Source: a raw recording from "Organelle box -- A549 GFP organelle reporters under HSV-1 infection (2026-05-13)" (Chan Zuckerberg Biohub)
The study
Live A549 human lung adenocarcinoma cells, each well carrying one of eight GFP-tagged organelle markers, are left uninfected or infected with mCherry-tagged herpes simplex virus 1 (HSV-1) at MOI 3 and imaged on a spinning-disk confocal.

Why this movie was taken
It is one of 15 infected fields (well B5) with GFP-tagged RPL36, a ribosome marker; 8 uninfected fields (well A5) are the control. It was not chosen for what it shows. One field is shown in four panels: top left, RPL36-GFP (maximum projection, which may not span the cells' whole depth); top right, label-free phase reconstructed from brightfield; bottom left, the virus's mCherry, which fills infected cells; bottom right, Hoechst (DNA). The last three are single planes. There are 8 frames, at 0, 3, 6, 9, 12, 15, 18 and 21 h after virus was added; 0.352 µm per pixel. Cells can move, divide or detach unseen between frames. Fluorescence is shown with gamma 0.7 at fixed contrast, and the brightest parts can saturate; bleaching, drift and focus are uncorrected. Fields of one well may overlap and are not independent replicates.

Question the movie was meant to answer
What, if anything, changes in the ribosome marker, cell shape, viral mCherry and nuclei over 21 h after virus is added, and how does this compare with uninfected cells?

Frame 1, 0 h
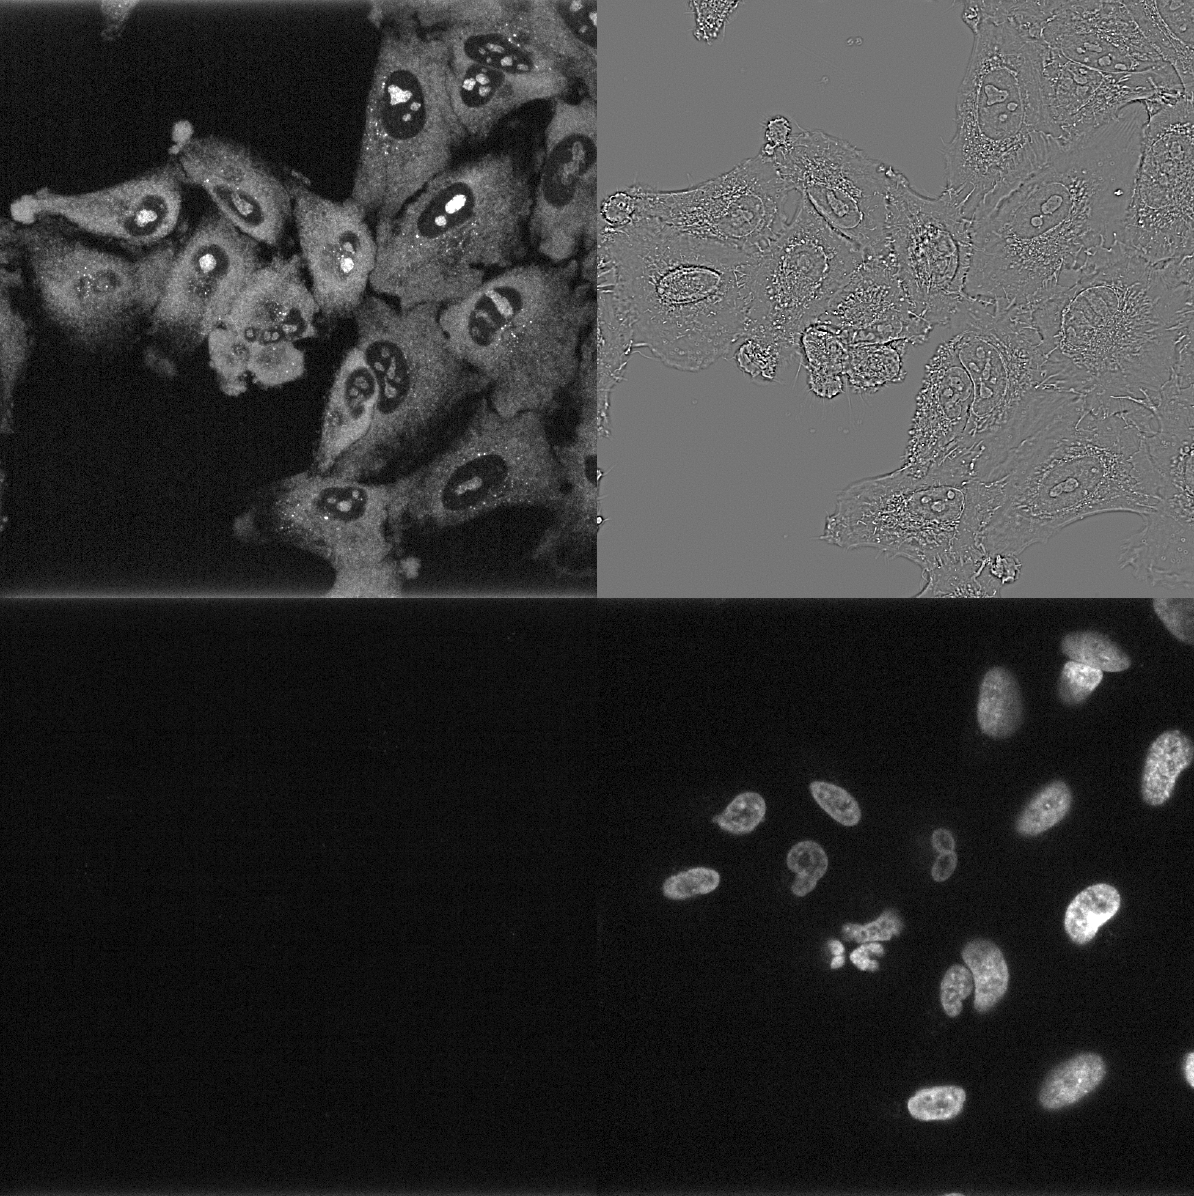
These A549 lung carcinoma cells are running normal ribosome production, and RPL36-GFP marks its two ends. RPL36 is a protein of the large ribosomal subunit: it is made in the cytoplasm, imported into the nucleus, built into pre-60S particles in the nucleolus, then exported to join translating ribosomes. The marker fits that route, with bright compact nucleoli, a dark nucleoplasm and a diffusely filled cytoplasm. Nucleolar brightness varies between cells, perhaps reflecting differences in ribosome production or tagged-protein expression. The scattered cytoplasmic puncta are unidentified, but uninfected cells have them too.

HSV-1 is known to deliver its DNA into the nucleus, replicate there, displace host chromatin and degrade much host mRNA, while still depending on host ribosomes to make its proteins. The experiment therefore asks whether nucleoli, the ribosome pool and nuclear architecture change as viral expression rises.

At 0 h no cell shows mCherry above background, as expected before viral genes are expressed. Most cells are flat and spread in a loose sheet with open gaps, and most nuclei are smooth ovals with nucleoli also visible in phase. Two rounded, blebbing neighbours hold small, bright, horseshoe-shaped nuclei with hardly any nucleolar RPL36-GFP; they are probably daughters just leaving mitosis. Several other nuclei are pinched or lobed. These shapes predate any plausible viral effect, so they should not later be credited to infection.

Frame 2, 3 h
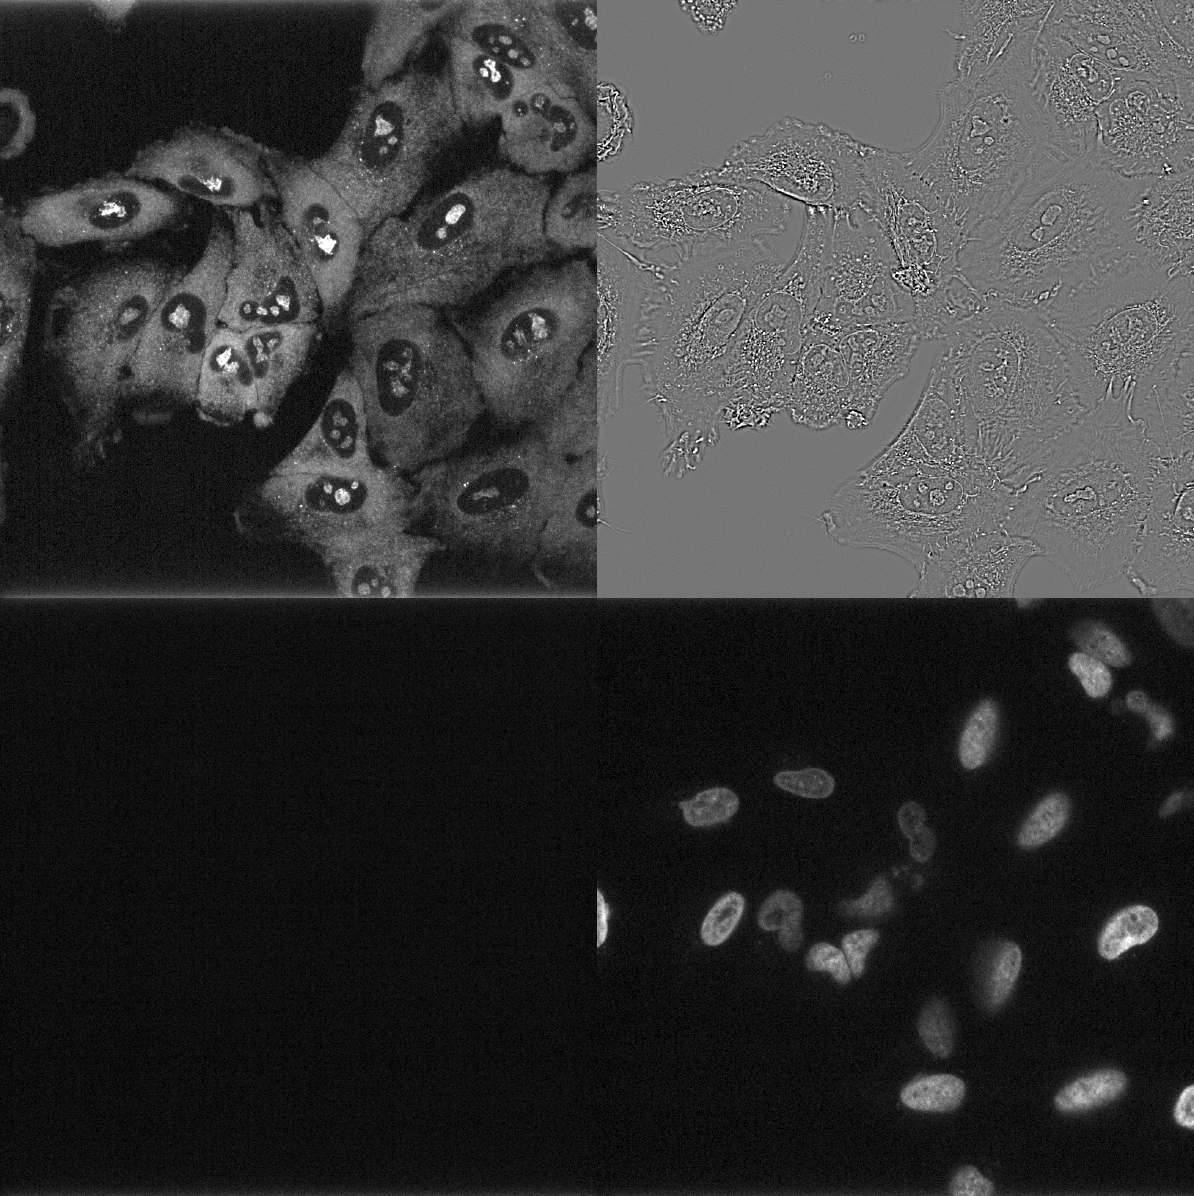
The cells are still behaving like a healthy, motile A549 sheet. No cell shows mCherry above background, so any infection has not yet produced detectable reporter. HSV-1 could already have delivered its genomes and begun immediate-early transcription, but these frames cannot show that.

The clearest change is in the two rounded neighbours. They have flattened side by side, and their small horseshoe nuclei have become larger and smoother, with bright RPL36-GFP nucleoli where signal was weak. This fits sister cells leaving mitosis, when nuclei expand and nucleoli reassemble as rRNA synthesis resumes. The lobed nucleus of the flat cell above them remains irregular. The small DNA bodies near it lie over a phase-dense fragment, so they are more likely the remnant of a dying cell than micronuclei.

Elsewhere, cells have shifted and spread, narrowing the gaps in the sheet. Nucleoli remain bright against a dark nucleoplasm. Several, mostly among the cells bordering the open gap, are already more jagged in outline, although the cytoplasmic pool persists and ribosome assembly shows no clear disruption. Dimmer Hoechst in some nuclei may just reflect focus.

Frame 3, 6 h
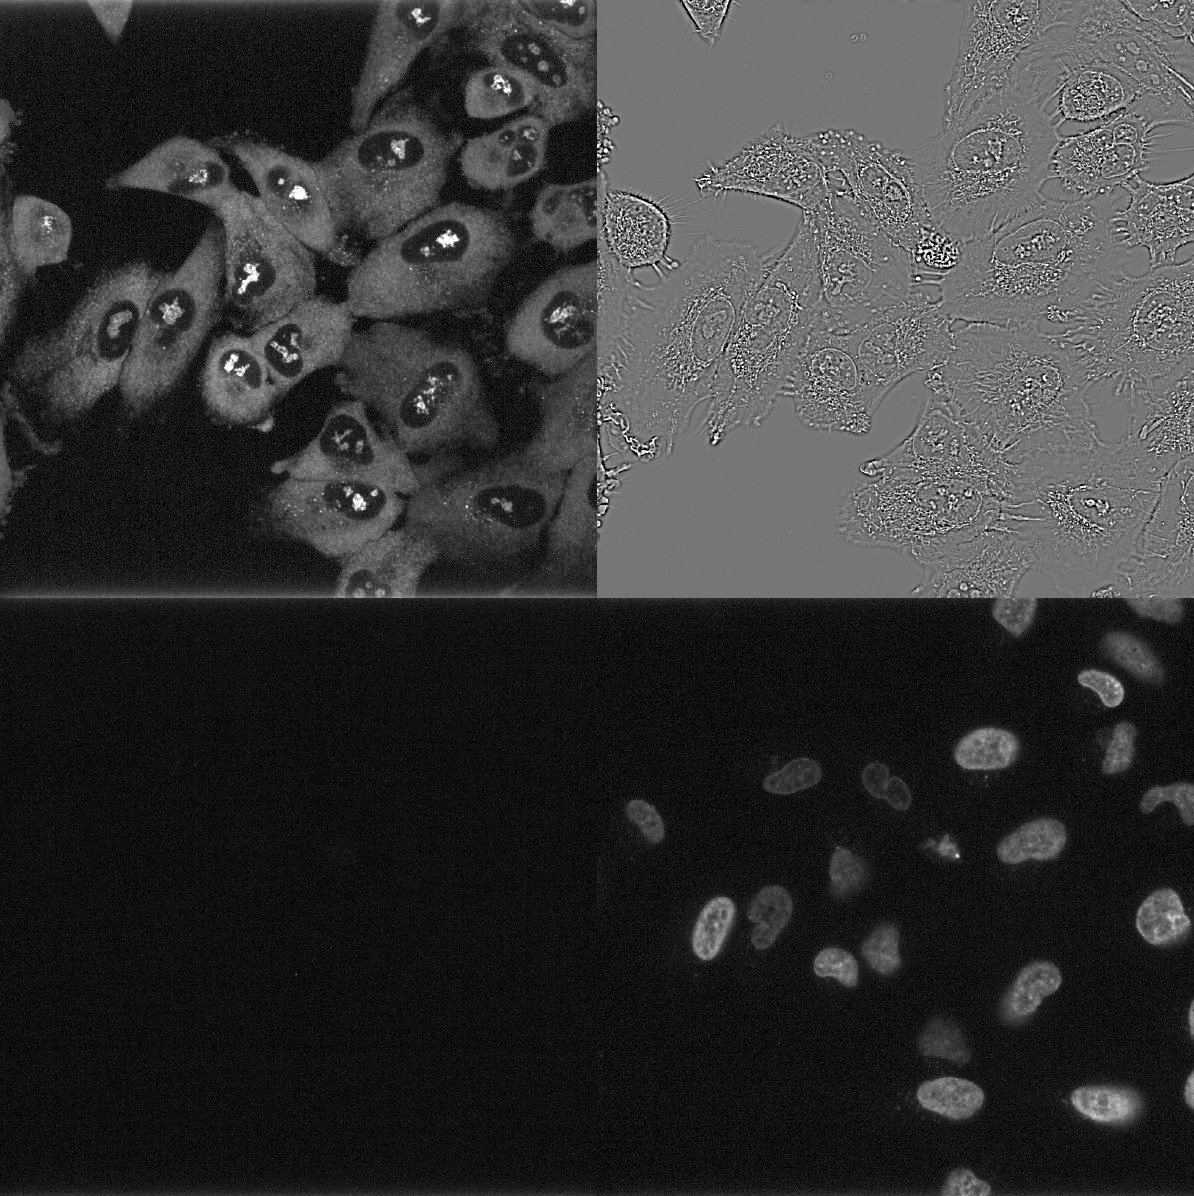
The cells' ribosome assembly sites are now being reorganised before clear viral reporter expression. In many cells, smooth, rounded RPL36-GFP nucleoli have become jagged, branched or granular; in the central flat cell, they have broken into a string of bright clumps. The nucleoplasm stays dark and the cytoplasmic pool remains, so ribosomal protein still concentrates in nucleoli, but pre-60S assembly or the underlying rRNA transcription may be altered. Uninfected cells imaged the same way keep compact nucleoli at this time, which makes imaging stress an unlikely cause. HSV-1 is known to disaggregate nucleoli and redistribute nucleolar proteins [PMC13757682], so early infection is plausible, although a response to the inoculum itself is not excluded.

Several cells have also pulled in their margins, most clearly at the upper right, where compact cells trail retraction fibres, suggesting weakened adhesion or raised contractility. Uninfected sheets keep closing their gaps over the same hours. Hoechst shows no consistent chromatin displacement.

The only hint of mCherry is a very faint patch over a shrunken body with fragmented DNA, possibly autofluorescence from a dying cell or remnant.

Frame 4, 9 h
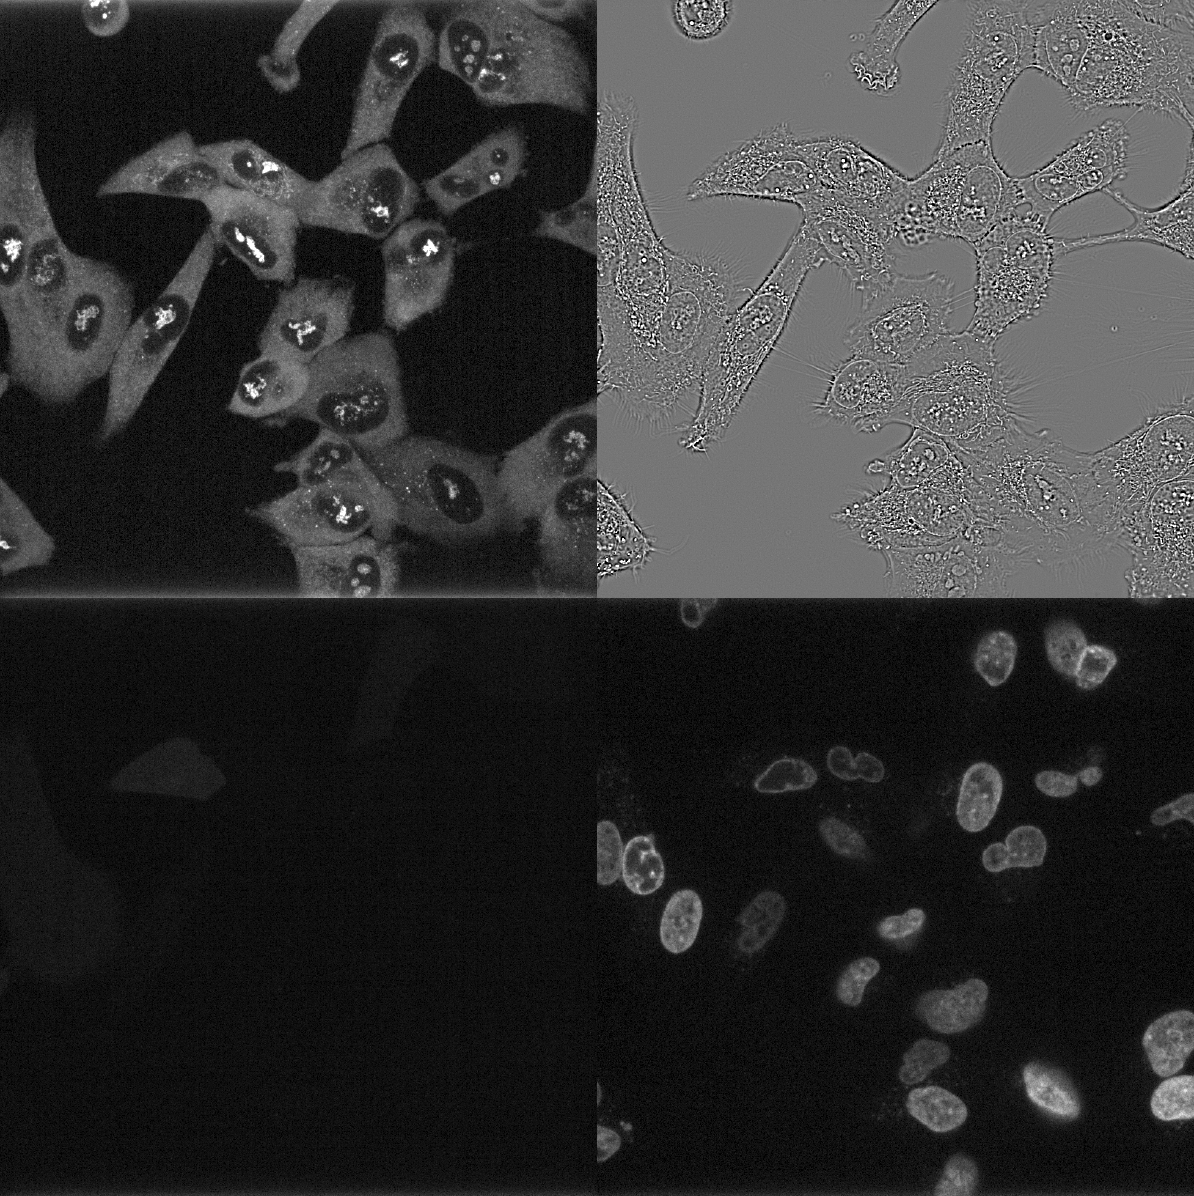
Viral gene expression has become detectable, and its strongest reporter cell shows coordinated nuclear remodelling. mCherry fills the pointed cell at the left end of the central chain; there, Hoechst has shifted from a fairly even nucleus to a thin peripheral rim, and the bright nucleolar RPL36-GFP clump has become faint, scattered granules. This fits expanding HSV-1 replication compartments pushing host chromatin aside while nucleolar pre-60S assembly falters. Cytoplasmic RPL36-GFP persists, as expected if existing ribosomes survive to translate viral mRNA.

At the left edge, a mass holding at least three nuclei carries one fainter, nearly even mCherry level with no clear internal border, so its cells have probably already fused. One of its nuclei has a rim, coarse DNA clumps and a granular nucleolus, while another still looks ordinary. The upper column cell is about as bright as that mass and its chromatin is also moving outward. Other nuclei are marginated with no detectable reporter, so margination may precede detectable mCherry. Most cells retain bright, jagged nucleoli, suggesting asynchronous infection; in other single-cell work the onset of HSV-1 expression differed by more than 3 h between cells [PMC5671993].

Many cells have narrowed or retracted, widening gaps and leaving fibres, and reporter-negative cells do so too. Uninfected sheets are still spreading at this time. The faint patch seen at 6 h has gone, making autofluorescent debris more likely.

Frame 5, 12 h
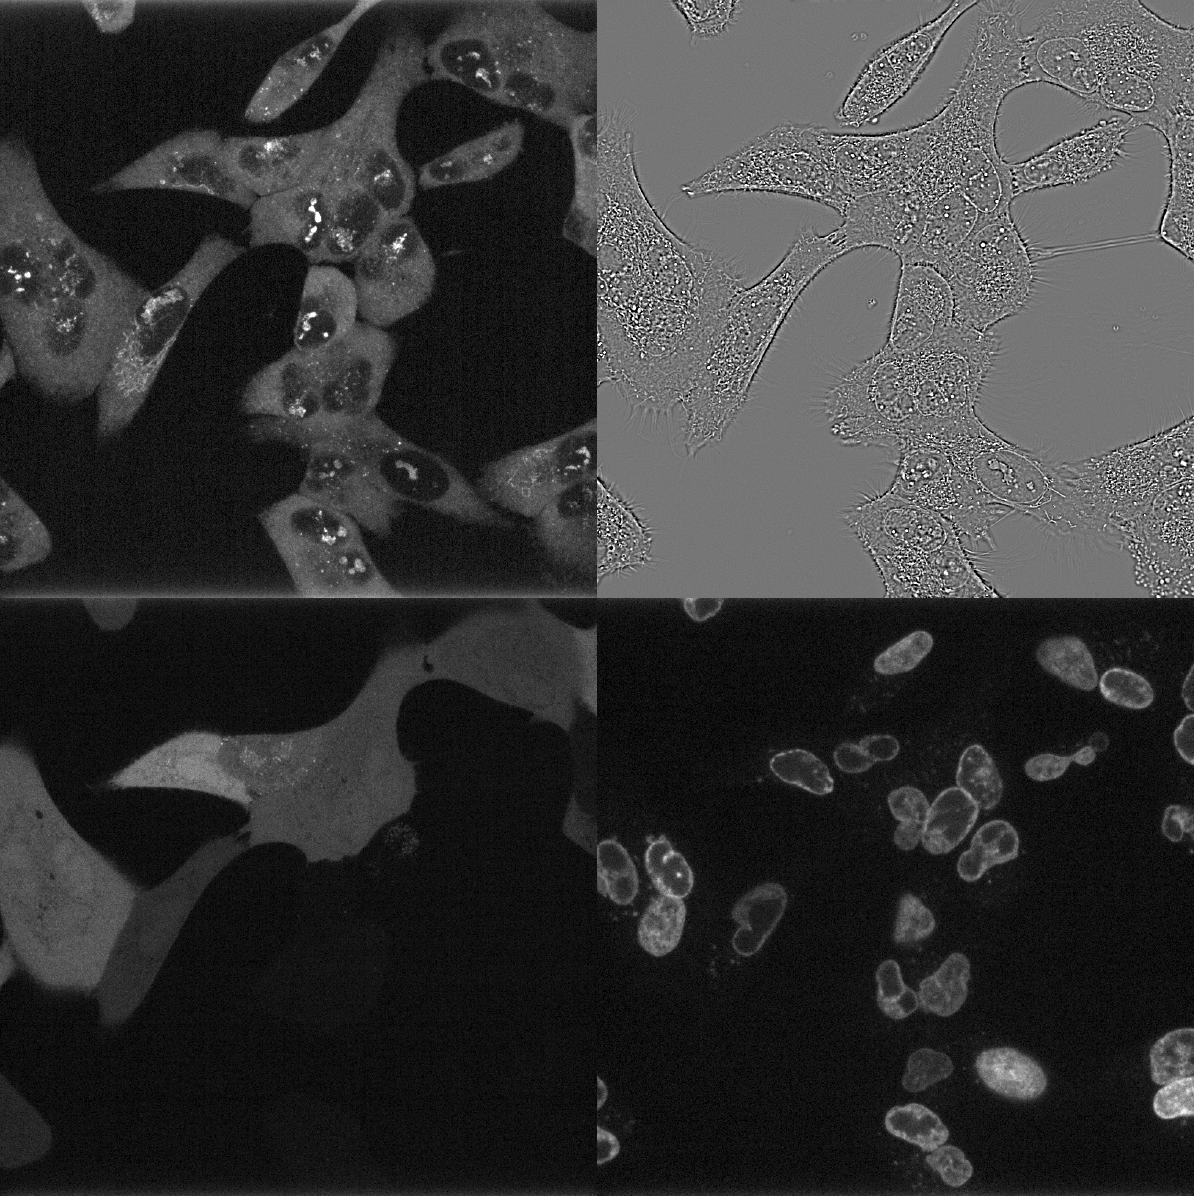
Infected cells now appear to be fusing into a larger syncytium as viral expression climbs. The upper column cell and central cells have lost most visible borders in phase, their nuclei have gathered together, and mCherry spreads through them at nearly one level, as expected if cytoplasm mixes. HSV-1 entry glycoproteins also drive cell fusion [PMC5334651]. The pointed cell keeps a sharp mCherry boundary and is the brightest. Its nucleus has grown from about 235 µm² at 6 h to about 300 µm², consistent with expanding replication compartments. The cell between it and the syncytium has an intermediate, speckled mCherry level, so it has probably not merged either.

Chromatin margination has spread. In the elongated cell beside the left mass, Hoechst and the bright nucleolar RPL36-GFP have both been pushed to one side of the nucleus, leaving a cleared interior; the nucleolus is displaced rather than lost. A thread-like RPL36-GFP network has also appeared in its cytoplasm, perhaps ribosomes redistributed along another organelle. Nucleoli in the central mass vary from bright to granular, so shared mCherry no longer reports each nucleus's infection stage. A cell under the syncytium has fine mCherry granules inside its cleared nucleus without diffuse reporter. Several lower cells show chromatin clearing with little or no mCherry; one flat cell retains even chromatin and a compact nucleolus.

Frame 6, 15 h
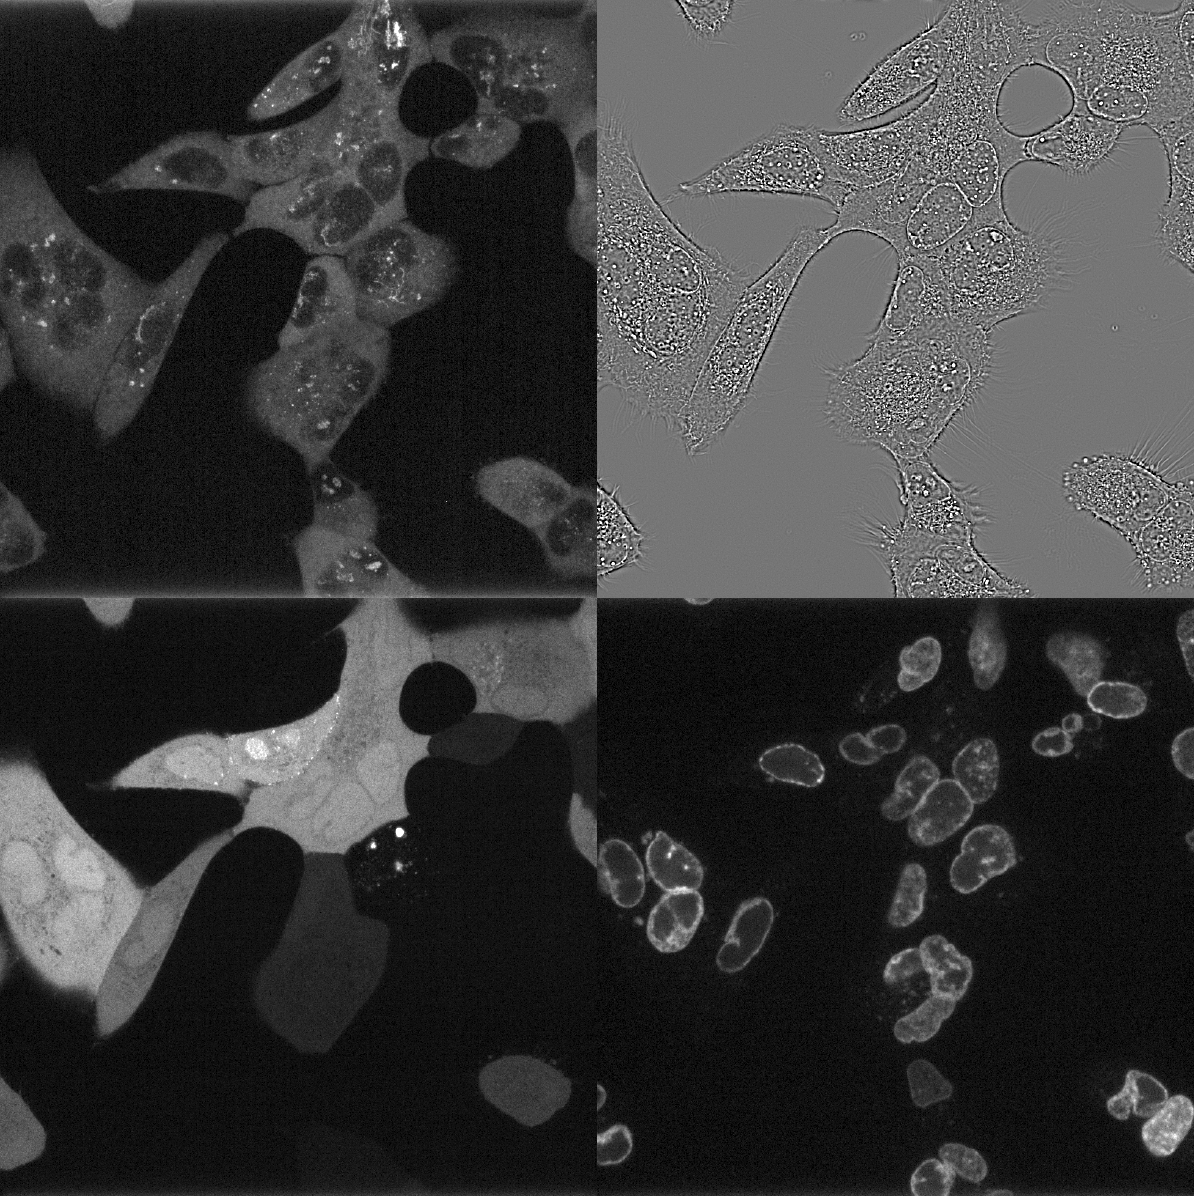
Infection is spreading and deepening across the field: mCherry rises sharply in the left and central syncytia and appears in cells that had little or none. It is now brighter in the nuclei than in the surrounding cytoplasm of both masses. In the lower column, nuclei have clustered and neighbouring cells carry a faint mCherry level with no step between them, which suggests fusion; however, the uppermost cell keeps a sharp RPL36-GFP edge against the rest, so mixing is incomplete or the cells overlap.

The central syncytium's bright nucleolus has broken into granules as its nuclei show more Hoechst clearing, and nucleoli also fragment in the left mass. The thread-like RPL36-GFP network in the elongated cell has gone. Cytoplasmic RPL36-GFP persists, so ribosome assembly sites seem to fail before the ribosome pool. A nucleus newly in view at the top keeps a bright nucleolus within the evenly labelled central mass, perhaps because its cell fused recently.

The cell beside the pointed one is brighter than the syncytium, with mCherry concentrated over its nuclei and puncta along its edge, so it remains separate. The granules in the nucleus under the syncytium have given way to a few bright foci, still with almost no diffuse reporter. These may be viral assembly sites or reporter aggregates; the movie cannot distinguish them. The flat cell with the compact nucleolus is no longer in its place, having moved or detached unseen.

